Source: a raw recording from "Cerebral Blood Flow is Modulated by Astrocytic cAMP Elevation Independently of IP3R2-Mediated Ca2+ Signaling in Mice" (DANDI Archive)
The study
The authors ask whether a rise in astrocyte cAMP changes the diameter of brain blood vessels, and whether that needs calcium release through the IP3 receptor type 2. A bacterial adenylyl cyclase that makes cAMP under blue light (bPAC) is expressed in mouse cortical astrocytes by AAV.

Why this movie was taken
It is one of many raw recordings, not chosen for what it shows, from bPAC and control mice given blue pulses of different lengths. Female C57BL/6j mouse, 11 weeks, bPAC in astrocytes, ketamine-xylazine anaesthesia; somatosensory cortex from above, one-photon macroscope, 560 nm excitation. Astrocytes carry Pink Flamindo (brighter when cAMP rises); vessels are dark and single cells are not resolved. Left: fluorescence, fixed contrast. Right: smoothed change from the first 18 s (mid-grey none, white +29.2%, black -29.2%). Blue light 18.9 to 21.9 s; an even flash then is light leaking into the camera. 150 frames, 0 to 119.2 s, 0.8 s apart, each averaging 4 raw frames; an excerpt (raw frames 231-830 of 1600). Motion and bleaching are uncorrected; blood volume, movement and bleaching also change brightness. Scale not recorded.

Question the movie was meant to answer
Does the astrocyte cAMP signal change after a 3 s blue-light pulse, and if so when, where and for how long?

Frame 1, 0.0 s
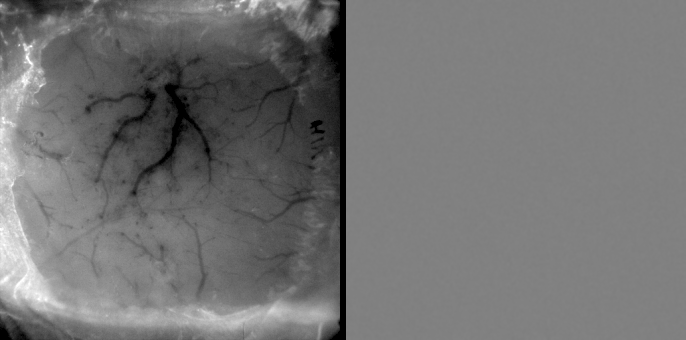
The astrocytes of this somatosensory cortex are at rest, with about 19 s without blue light before the pulse at 18.9 s. They tile the tissue between the vessels and wrap the vessel walls with endfeet, so a messenger inside them is well placed to influence vascular tone. Their cAMP normally reflects a balance between adenylyl cyclases, driven for example by noradrenaline acting on beta receptors (PMC6981284), and the phosphodiesterases that break it down; xylazine, which suppresses noradrenaline release, probably keeps that natural drive low here. The experiment bypasses receptors: blue light should switch on bPAC and make cAMP directly inside the astrocytes, with Pink Flamindo reporting any rise as brighter fluorescence.

Sensor fluorescence now forms a diffuse glow across the exposed cortex, pooled from many unresolved cells. Surface vessels cut through it as dark branching trees because blood carries no sensor and haemoglobin absorbs the light; the dark dots are probably vessels diving into or rising out of the cortex. The brighter rim is likely tissue or material at the window edge, not high cAMP. The change map is almost uniformly mid-grey, so cAMP sits near its baseline average everywhere, although raw brightness cannot give its absolute level.

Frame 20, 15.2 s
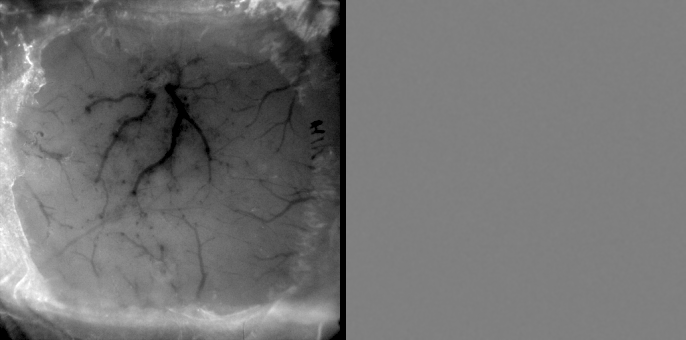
The astrocytes hold cAMP steady through this pre-pulse stretch: Pink Flamindo fluorescence stays within frame-to-frame noise across the cortex, with no patch, wave or vessel-hugging change in the change map. Synthesis and breakdown therefore appear balanced at this resolution, though opposite changes in neighbouring cells would average out. The 560 nm excitation is not causing a visible build-up of cAMP, as expected because bPAC's flavin absorbs blue light; a constant low dark activity would be hidden in the baseline.

The surface vessels also keep their visible calibre and darkness, so no large shift in blood volume is disturbing the signal, and bleaching is too slight to see over 15 s. This gives a stable reference for the pulse, now less than 4 s away.

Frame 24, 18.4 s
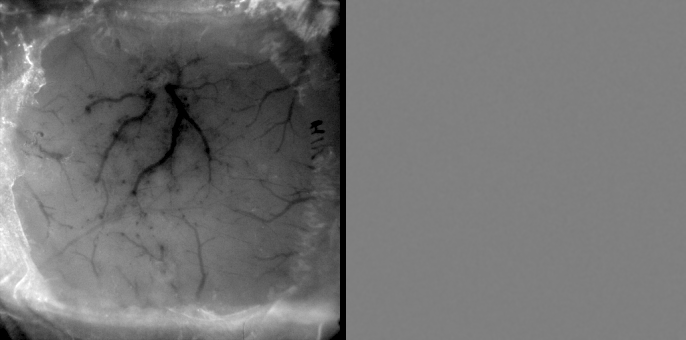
The astrocytes reach the end of the dark period with cAMP still at its resting level. Pink Flamindo fluorescence shows no rise, fall or local patch beyond noise between 15.2 and 18.4 s, and the surface vessels keep the same visible outline and darkness. No blue-light flash has appeared yet, so bPAC has probably made little or no extra cAMP.

This steadiness means that any sustained rise after the pulse is unlikely to be continuing a trend already under way. It cannot by itself show that bPAC is the cause, since blue light could also act on the sensor or tissue; control mice are needed for that. Light leaking into the camera will also obscure the first seconds of the response, so the clearest test for cAMP is whether brightness stays raised after 21.9 s, when the light is off and phosphodiesterases should be working against whatever bPAC has made.

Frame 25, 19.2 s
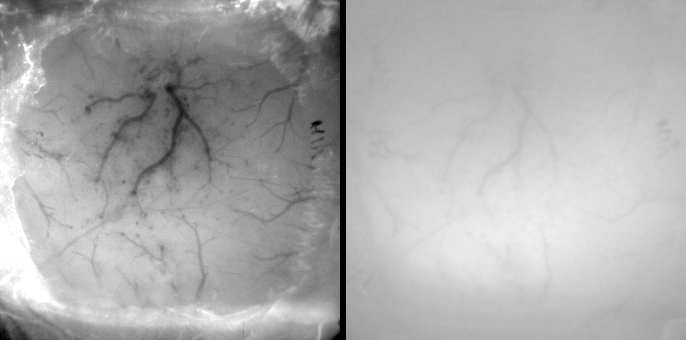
The astrocytes are now under blue light, and bPAC should be absorbing it through its flavin and starting to convert ATP to cAMP, but this frame alone cannot separate that product from the light. The whole field brightens in one 0.8 s step, including the blood-filled vessels and the window rim, as expected when stimulus light leaks into the camera. Part of the step could already be Pink Flamindo: in neurons, currents driven by bPAC's cAMP peak about 1.2 s after the start of a light flash (PMC8522238), so an early rise need not wait for the light to end.

The broad peak over one part of the cortex probably follows, at least partly, the spread of the blue light. That could mean that bPAC is driven unequally across the tissue, and any early cAMP signal there would add to the same peak. The surface vessels brighten less than their surroundings, probably because haemoglobin absorbs blue light strongly. Their outlines give no sign of dilation or constriction yet.

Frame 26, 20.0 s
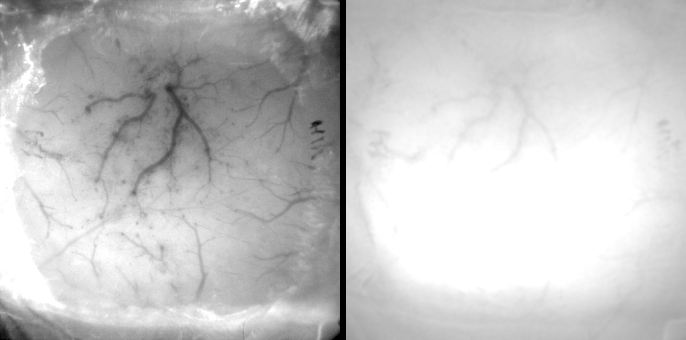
BPAC is probably making cAMP throughout this second within the pulse, and Pink Flamindo has probably begun to report it beneath the leak. From other work in neurons, currents driven by bPAC's cAMP peak about 1.2 s after the start of a light flash and halve over about 10 s (PMC8522238). The change map climbs again from 19.2 to 20.0 s, keeping the same broad peak and also lifting blood-filled vessels and the window border. The previous averaged frame may have caught only part of the lit period, but that alone would scale every area alike. Instead the cortex around the vessel-tree root gains about 60% on its earlier rise while the border gains only about 40%, and in a control mouse the leak is almost flat once fully on. Some of the climb is therefore likely to be sensor responding to new cAMP.

The white area has passed the +29.2% limit, so its edge is where the display saturates, not the boundary of an astrocyte response. Probably it marks where blue light and the early sensor response together are strongest. In raw fluorescence the surface branches show no resolved dilation or constriction about a second into the pulse.

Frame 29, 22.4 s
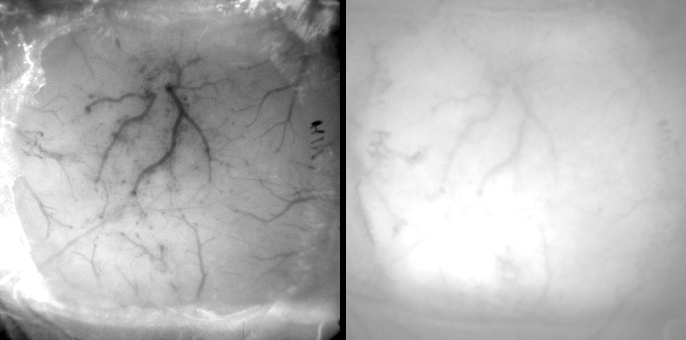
The astrocytes probably now hold raised cAMP. Blue light ended at 21.9 s, yet Pink Flamindo remains about 21% above baseline on average across the cortex and past +29.2% in one region. From other work, bPAC's cAMP output fades over seconds after light ends, so synthesis may still be matching or outpacing phosphodiesterases. The change map also strengthened between 20.0 and 20.8 s, under presumably steady light, so cAMP was probably already rising beneath the leak.

The strongest signal now sits to one side of the earlier flash peak, with a weaker patch around a small vessel cluster. This may reflect uneven bPAC or sensor expression as well as illumination. Larger vessels rise less than the surrounding tissue, as expected for blood without sensor, and their branches show no resolved change in calibre.

Blue light can brighten mApple-based red sensors without any change in their target (PMC13167472), and Pink Flamindo is built on mApple, but blue light alone did little to it in cultured cells (PMC5544736). The window border also stays raised by 9 to 10%, nearly half the tissue value, probably because glow from the cortex scatters there or sensor lies beneath it. Persistence over the coming seconds would favour a cAMP response.

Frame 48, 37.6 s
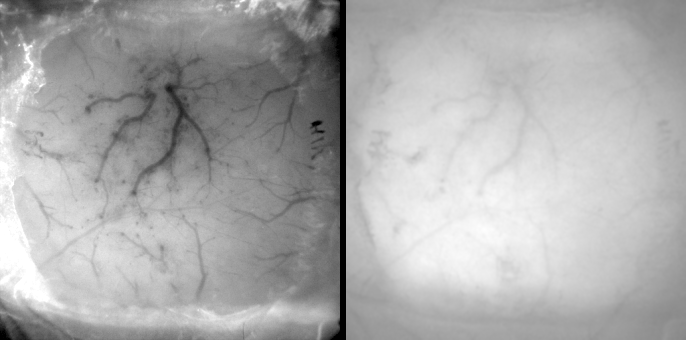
The astrocytes most likely still hold raised cAMP almost 16 s after the light went off, because Pink Flamindo stays about 16 to 24% above baseline over most of the exposed cortex. This persistence rules out the leak. A slow light effect on the sensor is also unlikely: in a control mouse given a 3 s blue pulse, fluorescence was back at its earlier level within about 3 s of the flash.

The signal slips by less than 1% of baseline by 24.8 s and then sags only slowly, losing about another 2% by 37.6 s. The lack of a further climb does not show that synthesis has stopped, because a sensor near saturation would also sit on a plateau. In the same mouse, a 1 s pulse lifted the sensor about as high, which favours saturation. The early slip may be brief sensor brightening fading, which the control mouse shows at a similarly small size.

The strongest region stays in place and no travelling front appears, consistent with local production set by illumination and expression. Surface vessels still rise less than surrounding tissue, and no dilation is resolved in their branches, though changes of a few per cent could be missed.

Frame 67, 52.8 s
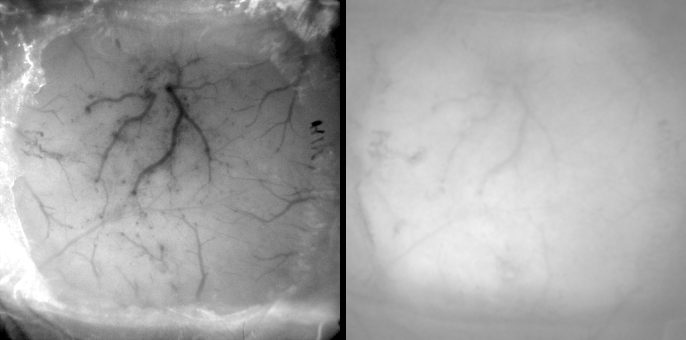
The astrocytes are probably clearing their cAMP, but slowly: about 31 s after the light went off, Pink Flamindo is dimmer than at 37.6 s yet still about 16% above baseline on average. The fall is small, with no rebound or second rise, and it steepens slightly toward the end. A pure exponential clearance would slow down instead, so the sensor is probably only now leaving a near-saturated range as phosphodiesterases outpace a dwindling bPAC supply. Fluorescence does not track cAMP linearly, so this decay is not a direct clearance rate.

The tissue keeps its broad pattern but has begun to diverge. The strongest region loses about a tenth of its rise in this interval, while cortex at and beyond the root of the main vessel tree loses about a fifth. No front spreads, which supports each area clearing its own cAMP rather than passing it outward.

The surface vessels show no resolved change in calibre and still stand out as smaller rises. Increased blood volume in unresolved vessels could add to the dimming by absorbing light; bleaching adds little, since control mice dim by under 1% over a comparable time.

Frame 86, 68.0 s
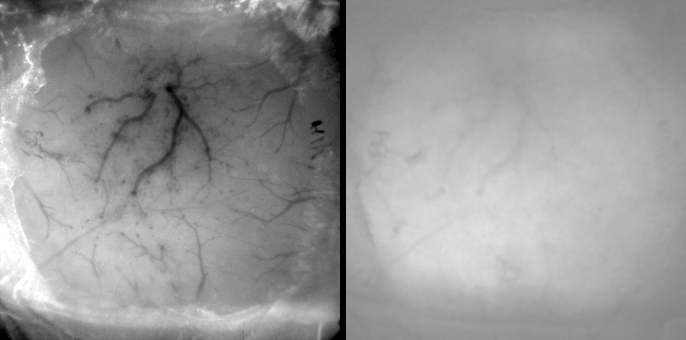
The astrocytes are probably still clearing cAMP and have not returned to rest: 46 s after the light ended, Pink Flamindo is lower than at 52.8 s but remains about 12 to 13% above baseline on average. The fall is steeper than before, without a rebound or a second rise, as expected if phosphodiesterases are working against little remaining bPAC output and the sensor is leaving saturation.

The decline is uneven. Tissue around the root of the main vessel tree has dropped to about half its earlier rise, and the cortex beyond it slightly further, while the strongest region keeps about two thirds. Higher cAMP holding the sensor nearer saturation may explain part of this. It is not enough alone, because cortex to one side of the tree, which began no higher than the root, now stays clearly brighter; bPAC output or breakdown may differ locally. Extra blood absorbing light near the large vessels could also contribute.

The vessels fade into the change map as the surrounding tissue falls toward their smaller signal, which fits a source in sensor-bearing tissue. They show no resolved change in calibre.

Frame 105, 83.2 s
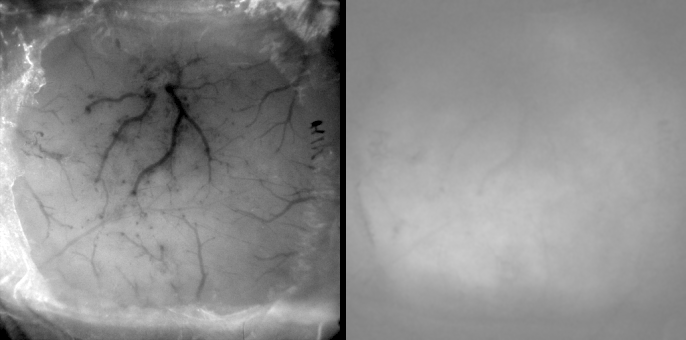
The astrocytes have probably cleared much of their cAMP by now, about 61 s after the light ended, but recovery remains uneven. Pink Flamindo dims steadily through this interval with no rebound. Tissue around the root of the main vessel tree is down to about a quarter of its rise, near +5%, while the strongest region still holds about half, near +14%. That region is now falling as fast as the rest, which fits the sensor leaving a near-saturated range as phosphodiesterases lower cAMP. A 1 s pulse in the same mouse supports this: it raised the sensor about as high but fell to half some 16 s sooner.

The raised area appears to shrink away from the vessel root, but no sharp front sweeps through the tissue. The areas that rose less mostly recover first, as a graded signal would, yet cortex to the far side of the tree began lower than the root and is now higher. Local differences in cAMP production or breakdown are therefore likely too. Near-baseline fluorescence is not proof of resting cAMP, since bleaching or extra absorbing blood could hide a remainder.

The large vessels have almost merged with their surroundings in the change map as the tissue signal falls, and no change in their calibre is resolved.

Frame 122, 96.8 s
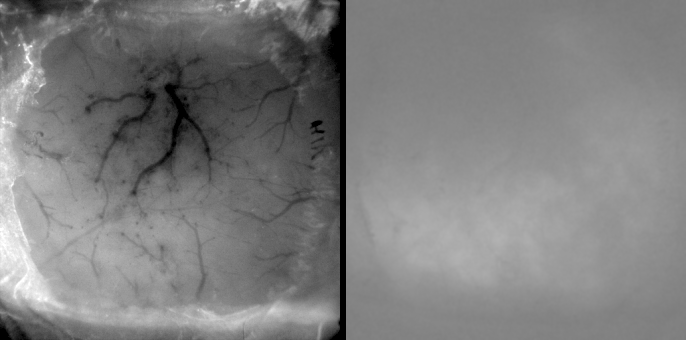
The astrocytes around the root of the large vessel tree have probably returned close to resting cAMP 75 s after the light ended, while those in the strongest region still hold about a third of their rise, near +8.5%. Pink Flamindo falls throughout this interval, with no pause or rebound, and the strongest region is now losing signal faster than at any time since the pulse. Phosphodiesterases lowering cAMP through the range where the sensor responds best would produce that.

The recovery is not a simple uniform fade. Tissue around the root drops to about +1% and that among the lower branches to about +4%, whereas cortex to one side, raised about as much as the lower branches at 83.2 s, stays nearer +5%. A graded signal falling everywhere at once therefore cannot be the whole explanation. Faster cAMP breakdown near the tree is possible, but so is extra blood there absorbing light.

The remaining signal looks mottled, perhaps reflecting uneven bPAC or sensor expression. The large vessels have almost vanished from the change map, and no calibre change is resolved, though that does not exclude small dilations or changes in unresolved vessels.

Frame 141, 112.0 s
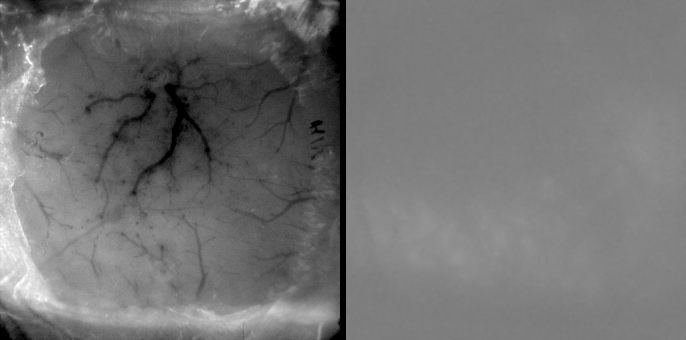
The astrocytes have now probably brought cAMP back close to rest over most of the cortex, 90 s after the light ended. A small excess of about 2% remains where the response was strongest, and a similar one in a patch to the far side of the vessel tree. Pink Flamindo falls throughout this interval without a rebound. Tissue already near baseline levels off, while the strongest region keeps falling, from about 0.4% per second before 107 s to 0.3% per second after it, as phosphodiesterases run short of excess cAMP.

The far-side patch is one of the areas that rose least after the pulse, so its slow recovery cannot be put down to a high start. Weaker local breakdown or a longer supply of cAMP are possible reasons. The remaining mottles stay in place as they fade, and the same mottles appear late in recovery after a 1 s pulse in this mouse, which favours fixed local differences in bPAC, sensor or breakdown over cAMP spreading between areas.

Tissue around the root sits just below its baseline and the cortex beyond it about 1% below. Control mice dim by 1 to 2% over the same time, so bleaching can account for this, and recovery may look slightly earlier than it is. No change in vessel calibre is resolved.

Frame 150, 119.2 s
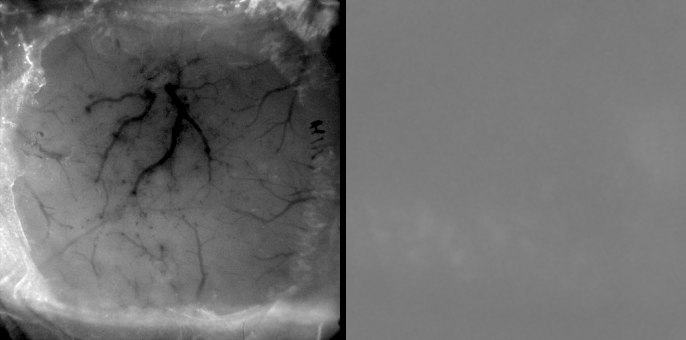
The astrocytes have probably returned cAMP nearly to rest 97 s after the light ended. Faint mottles of excess are left in the strongest region, and a broader patch near +1% persists to the far side of the vessel tree, in cortex that had responded only weakly. Pink Flamindo keeps falling in the strongest region at about 0.3% per second, without a rebound, as expected if phosphodiesterases are clearing the last excess. The mottles fade in place, again favouring local differences over spread.

Tissue around the vessel tree darkens to about 1% below baseline. Control mice dim by 1.5 to 2% over the same period, so bleaching can explain this and may hide a small remaining excess. The end of the cAMP response therefore cannot be timed exactly.

Overall, the movie supports a widespread, uneven astrocyte cAMP rise, already large as the light ended. The signal halved about 54 s after light-off and fell to a tenth after about 83 s. A control mouse given the same pulse shows no lasting rise, which supports bPAC as the cause. Vessel branches stay within about 5% of their resting width, so this recording resolves no accompanying dilation or constriction; the main trunk is too dark before and after the response to compare.

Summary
Cortical astrocytes set their cAMP by balancing adenylyl cyclases against phosphodiesterases. Here bPAC adds a light-driven source, and Pink Flamindo reports the result. Fluorescence was steady from 0 to 18.4 s, so there was no visible drift before the pulse. Blue light leaked into the camera from 19.2 s, unevenly and on top of a rise that was probably already starting. At 22.4 s, just after the light ended, the sensor was about 21% above baseline on average across the cortex and strongest in one region. It then held a near-plateau and was still about 18% up at 37.6 s; the window border was also raised, by about half as much, probably by scattered glow. The signal fell without a rebound, and the fall steepened until about 100 s, probably as phosphodiesterases cleared cAMP and the sensor left saturation. Tissue at and beyond the root of the main vessel tree recovered first. By 119.2 s only faint mottles in the strongest region and a weak patch to the far side of the tree remained. Vessel branches stayed within about 5% of their resting width; the main trunk was too dark to compare.

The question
Yes, apart from the exact onset and end. Pink Flamindo rises across nearly the whole exposed cortex, as 18.4 s compared with 22.4 and 37.6 s shows, so astrocyte cAMP most likely increases. It is strongest to one side of the main vessel tree. The rise begins during the pulse and is essentially complete as the light ends, but the leak at 19.2 to 21.6 s prevents exact timing. The average signal halves at about 76 s, 54 s after light-off, and reaches a tenth at about 105 s. Two other bPAC mice given 3 s pulses behave similarly. A control mouse given 3 s of blue light shows no lasting rise, so a direct light effect on the sensor is unlikely. Probable sensor saturation hides the true cAMP peak, and bleaching of 1 to 2%, seen in control mice, with blood volume, blurs the end point.

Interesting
First, a 1 s pulse in this same mouse raises the signal about as high, but it halves about 16 s sooner. More light therefore prolongs the fluorescence response rather than raising it, which suggests a near-saturated sensor and explains why the decay starts slowly and then steepens. I am fairly confident, from one pair of recordings. A lower-affinity sensor or a series of weaker pulses would test this.

Second, tissue at and beyond the root of the vessel tree recovers earliest, and the far side of the tree recovers late although it rose least. The same order of recovery appears after the 1 s pulse. Response height explains part of the order but not that far-side patch. It could have slower cAMP breakdown or a longer supply, while the root could have extra absorbing blood. Mapping bPAC and blue light, imaging haemoglobin absorption and blocking phosphodiesterases would separate these.

Third, the remaining signal breaks into mottles that fade in place (96.8 to 119.2 s), and the same mottles return after the 1 s pulse. They are therefore fixed local features, perhaps groups of astrocytes with more bPAC or sensor, or slower breakdown. Whether they are groups of cells is unknown. Two-photon imaging and staining of the same spots would test this.

